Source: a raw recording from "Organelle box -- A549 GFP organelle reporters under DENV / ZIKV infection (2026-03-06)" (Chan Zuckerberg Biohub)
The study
Live human lung adenocarcinoma cells (A549), each well carrying one GFP-tagged organelle marker, were imaged in 3D every 6 h on a spinning-disk confocal: two uninfected wells, one given dengue virus and one given Zika virus. The collection allows organelle markers and cell appearance to be compared across these conditions.

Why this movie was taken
It is one field of an uninfected control well (B5), one of 18 uninfected fields with this marker. Left panel: GFP-tagged ATP1B3, a plasma membrane marker, as a maximum projection that may not span the whole cell depth, shown with gamma 0.7 and fixed contrast; the brightest parts can saturate. Right panel: the same field in label-free phase reconstructed from brightfield, one plane. Scale 0.353 µm per pixel. Only 4 frames, at 0, 6, 12 and 18 h after the first; filming began a few hours after virus was added to the infected wells. Cells can move, divide or detach unseen between frames. No correction for bleaching, drift or focus. The field was not chosen for any event and may be uneventful.

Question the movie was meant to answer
Without virus, do the number, arrangement and shape of the cells and the distribution and brightness of ATP1B3 change over 18 h, and if so how?

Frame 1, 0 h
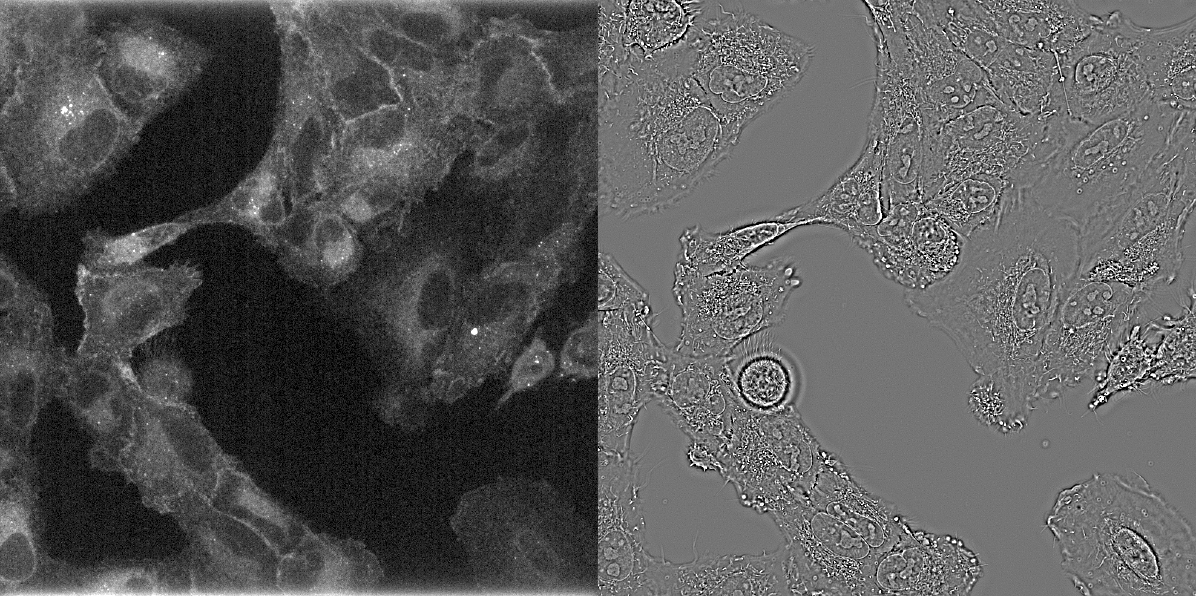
These A549 cells run on the Na⁺/K⁺-ATPase, the pump that exports sodium and imports potassium to sustain membrane potential and cell volume. ATP1B3 is one of its β subunits; in other work, β subunits help the catalytic α subunit fold, leave the ER and reach the surface, and contribute to adhesion between neighbours. The tagged protein therefore reports both surface membrane and its delivery route. With no virus present, the experiment asks how far growth, migration and division alone alter the cells and this marker over 18 h.

The culture is now subconfluent: spread, flat cells form islands around bare substrate, and one thin, stretched cell links two islands. ATP1B3 outlines some cell contacts and ruffled or spiky free edges, where membranes fold or lie side by side. It also marks nuclear rims, patches beside nuclei and scattered puncta, probably ER, Golgi and endosomal or lysosomal pools respectively. Nuclear interiors are dimmer, and brightness varies between cells, partly through thickness and perhaps expression.

One cell beside the lower-left island has rounded up, with fine fibres still reaching the substrate around it. This suggests mitotic entry, since retraction fibres commonly remain when cells round, but no chromosomes are resolved and detachment remains possible. Most others look well attached, with intact nuclei and nucleoli.

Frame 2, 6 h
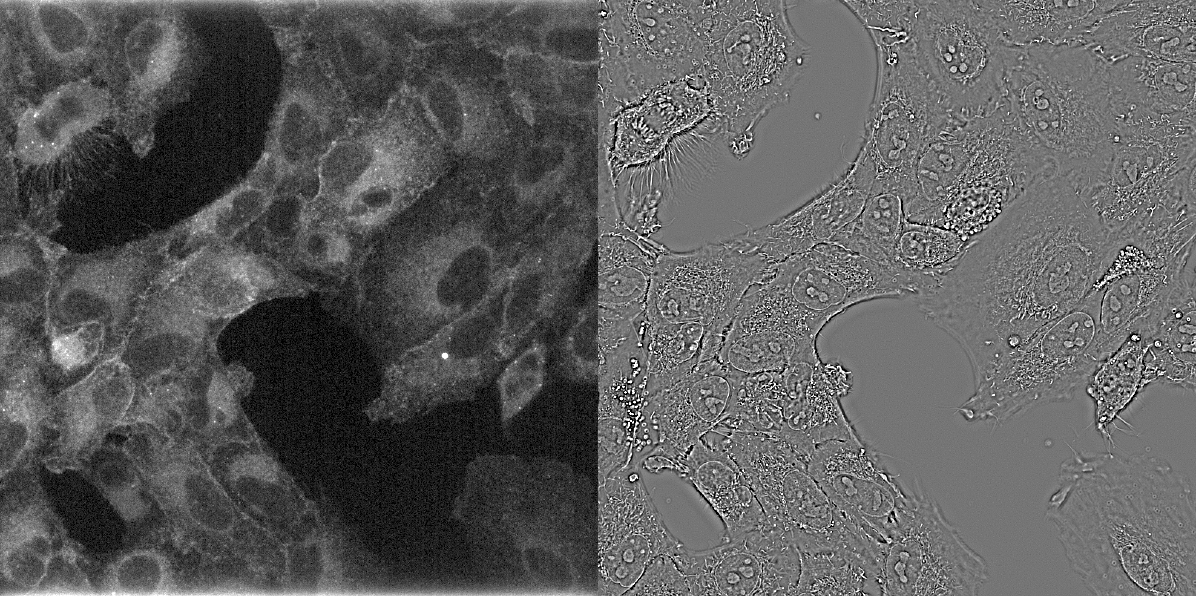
One A549 cell is caught in anaphase at the upper-left edge of the culture. Label-free phase resolves two sets of condensed chromosomes about 11 µm apart, with finger-like arms trailing toward a clear midzone, as expected when a spindle pulls sister chromatids toward opposite poles. The cell has drawn in but not fully rounded, and long retraction fibres carrying ATP1B3 still tie it to the substrate. Its ATP1B3 nuclear rim is gone and the marker fills the cytoplasm around a dim chromosome zone, which fits nuclear-envelope breakdown. It keeps bright puncta, and is probably the punctate cell that lay flat here at 0 h with an intact nucleus, so it entered mitosis within these 6 h. In other epithelial cells such fibres guide daughters back over the mother's footprint [PMC7614879].

The cells have also joined their islands into a more continuous sheet, cutting bare ground from about a third of the field to just over a fifth. A broad band of spread cells replaces the thin bridging cell. Migration and spreading probably did most of this; division and arrival from outside cannot be separated as sources of the extra nuclei on the left. The smooth, concave free edges suggest actomyosin tension along the margin. The rounded cell is gone and flattened cells occupy its site. That fits division and respreading, but no daughters can be assigned and detachment is still possible.

Elsewhere ATP1B3 keeps its earlier distribution and broadly similar brightness, and outlines several junctions in the newly joined region. One compact cell there has a much brighter patch beside its nucleus, probably from thickness or a concentrated Golgi/ER pool.

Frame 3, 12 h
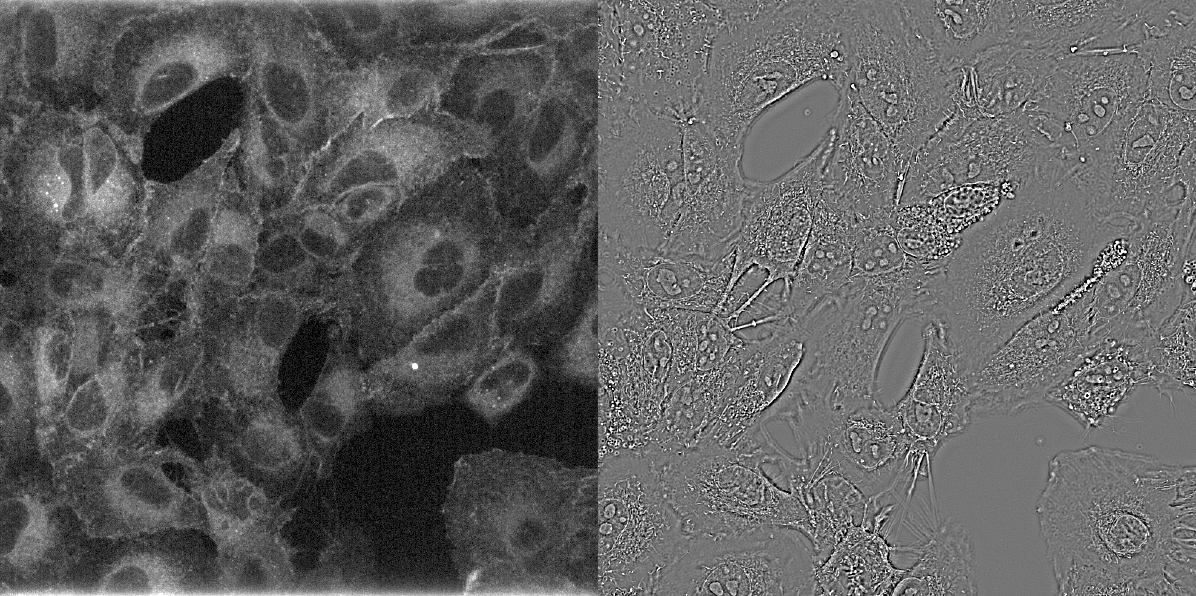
The dividing A549 cell has finished mitosis: where it was in anaphase at 6 h, two flattened cells lie with nuclei side by side and a marked ATP1B3-positive contact between them. They are almost certainly its daughters; cytokinesis and respreading fell between frames. Their perinuclear ATP1B3 pools are about equally bright, but most of the brightest puncta lie in the daughter nearer the field's edge. The anaphase cell already held most of them in that half, so these compartments seem to have been shared unequally, probably by position.

The sheet is still closing its bare ground, to about 11% of the field, now mostly by spreading and migrating inward from several sides. The upper-left gap has shrunk to a small oval hole, the lower-left gap has closed, and cells have crossed much of the central gap, leaving another hole and open substrate at lower right. The smooth, elongated hole margins fit continued tension. Elsewhere the sheet has opened small thin spots crossed by ATP1B3-positive strands, probably where neighbours pulled apart while still attached.

ATP1B3 still marks contacts, nuclear rims and puncta at broadly similar brightness. The compact cell's intense patch is no longer evident, which could reflect flattening, redistribution or movement. One granular, nucleated cell has lengthened against a larger neighbour. A second granular body along a cell contact has stretched from about 22 to 36 µm, but shows neither a nucleus nor an ATP1B3 outline of its own, so it may be a cell fragment or extension, or organelles crowded at the border.

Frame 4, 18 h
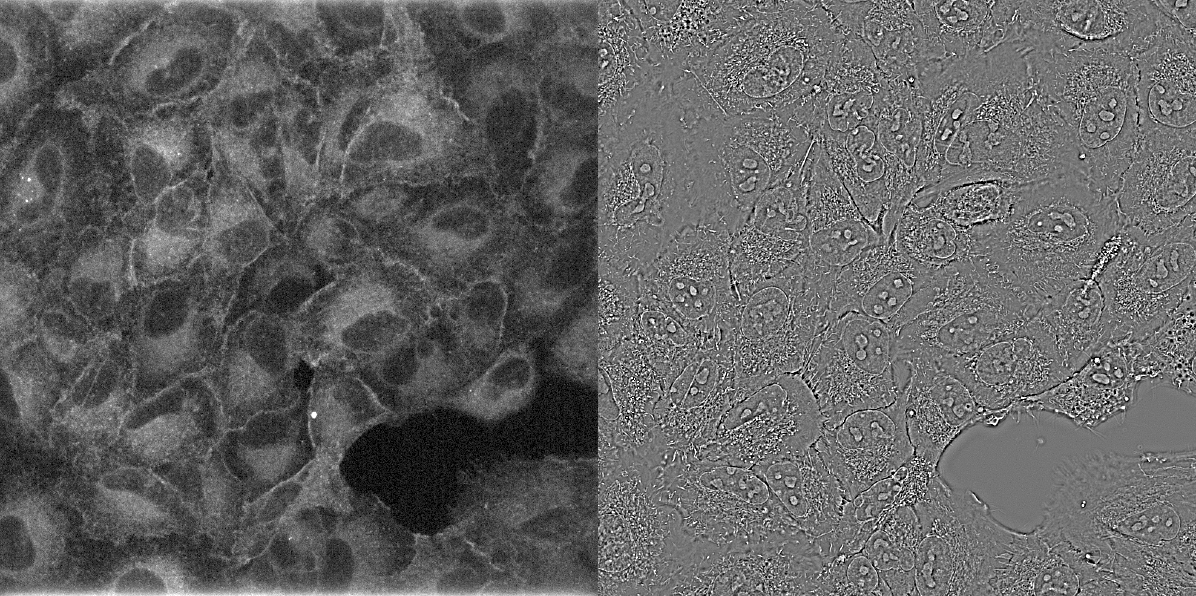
The A549 cells have nearly completed their sheet, leaving only about 6% of the field bare. They have covered the upper-left hole, reduced the central hole to a slit and narrowed the lower-right opening from several sides. The large cell at its far edge now has a spiky, ruffled margin facing the opening, suggesting protrusion, while smoother concave edges persist elsewhere. The strand-crossed thin spots are mostly covered, so those separations were temporary.

The daughters no longer sit side by side. A cell near the left edge with a few very bright puncta is probably the one that received most of them; the other may be a cell some 35 µm away, but its identity is uncertain. No cell is clearly rounded; mitosis could have occurred unseen.

With more neighbours in contact, ATP1B3 outlines more borders in total. Outlines fill only slightly more of the cell-covered area than at 0 h, so most of the gain probably comes from new contacts rather than extra pump at each one, though overlapping membranes and focus may contribute. Perinuclear pools and puncta persist at broadly similar brightness. Over 18 h without virus, then, cells rearranged substantially while ATP1B3 changed mainly with contact and shape, a baseline for infected wells.

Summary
The Na⁺/K⁺-ATPase maintains the ion gradients behind membrane potential and cell volume. ATP1B3, one of its β subunits, marks A549 surface membrane and probably the ER, Golgi and endosomal pools supplying or recycling it. At 0 h the cells formed islands joined by a stretched cell, with one rounded, probably mitotic cell nearby. By 6 h the islands had joined and flattened cells occupied the rounded cell's site, while another cell was in anaphase, its two chromosome sets about 11 µm apart and its ATP1B3-positive retraction fibres still attached. By 12 h two flattened cells lay where it had been, almost certainly its daughters, and smooth-edged holes were shrinking as neighbours spread inward; tension along their margins may have helped. By 18 h the sheet was nearly complete, with a narrow central gap and one lower-right opening left. Division, spreading and migration together can explain the filling. ATP1B3 outlined more contacts as cells packed, but kept its nuclear-rim, perinuclear and punctate pools.

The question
The movie answers this partly. Cell arrangement clearly changes without virus: separate islands (0 h) become a nearly continuous sheet (18 h), as bare ground falls from about 34% of the field to 22, 11 and 6%. Two other uninfected fields, one from another well, also fill in. Nuclei increase from roughly 34 to 49 by eye, counting those at the borders. Division is directly seen, as anaphase at 6 h and two daughters at 12 h, but its share cannot be fully separated from entry into the field. Many cells become more compact and polygonal, though large flat cells remain. Total ATP1B3 outline grows with the number of contacts, but outlines fill only slightly more of the cell-covered area, and another field of this well shows no such rise. Mean ATP1B3 signal over cells rises by about 12%, while the two other fields change by roughly 5 to 12% in opposite directions, so no consistent brightness change can be claimed; thickness, focus, saturation and bleaching are uncontrolled.

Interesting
1. One exceptionally bright ATP1B3-channel spot appears in every frame, shifting 11–14 µm per interval until 12 h, then lying about 39 µm away beside the central gap at 18 h. It may be a long-lived lysosomal or aggregated deposit carried by a migrating cell, or autofluorescent or adherent material. Its persistence is likely, its identity unknown. Faster imaging, LAMP1 staining and untagged cells would test this.

2. The anaphase cell's retraction fibres carry ATP1B3, and its daughters have similarly bright perinuclear pools but unequal bright puncta: about six of the brightest in one, one in the other. Pump-containing membrane may stay on the fibres for respreading, and dispersed ER/Golgi pools may divide evenly while a few large endosomal or lysosomal bodies go wherever they happen to lie. Fibre signal and unequal puncta are clear; both interpretations are tentative. Minute-scale imaging with DNA, Golgi and LAMP1 markers would test them.

3. Two granular bodies become narrow among flat neighbours. One is a nucleated cell pressed against a larger neighbour. The other, along a cell contact, lengthens from about 22 to 36 µm between 6 and 12 h and is about 24 µm at 18 h, without a visible nucleus or ATP1B3 outline of its own. The first could be compressed, overlapping, stressed or being extruded; the second could be a fragment, an extension or crowded organelles. The shapes are clear; cause and identity are not. Membrane labelling in 3D, with DNA, caspase and viability reporters, would distinguish these.

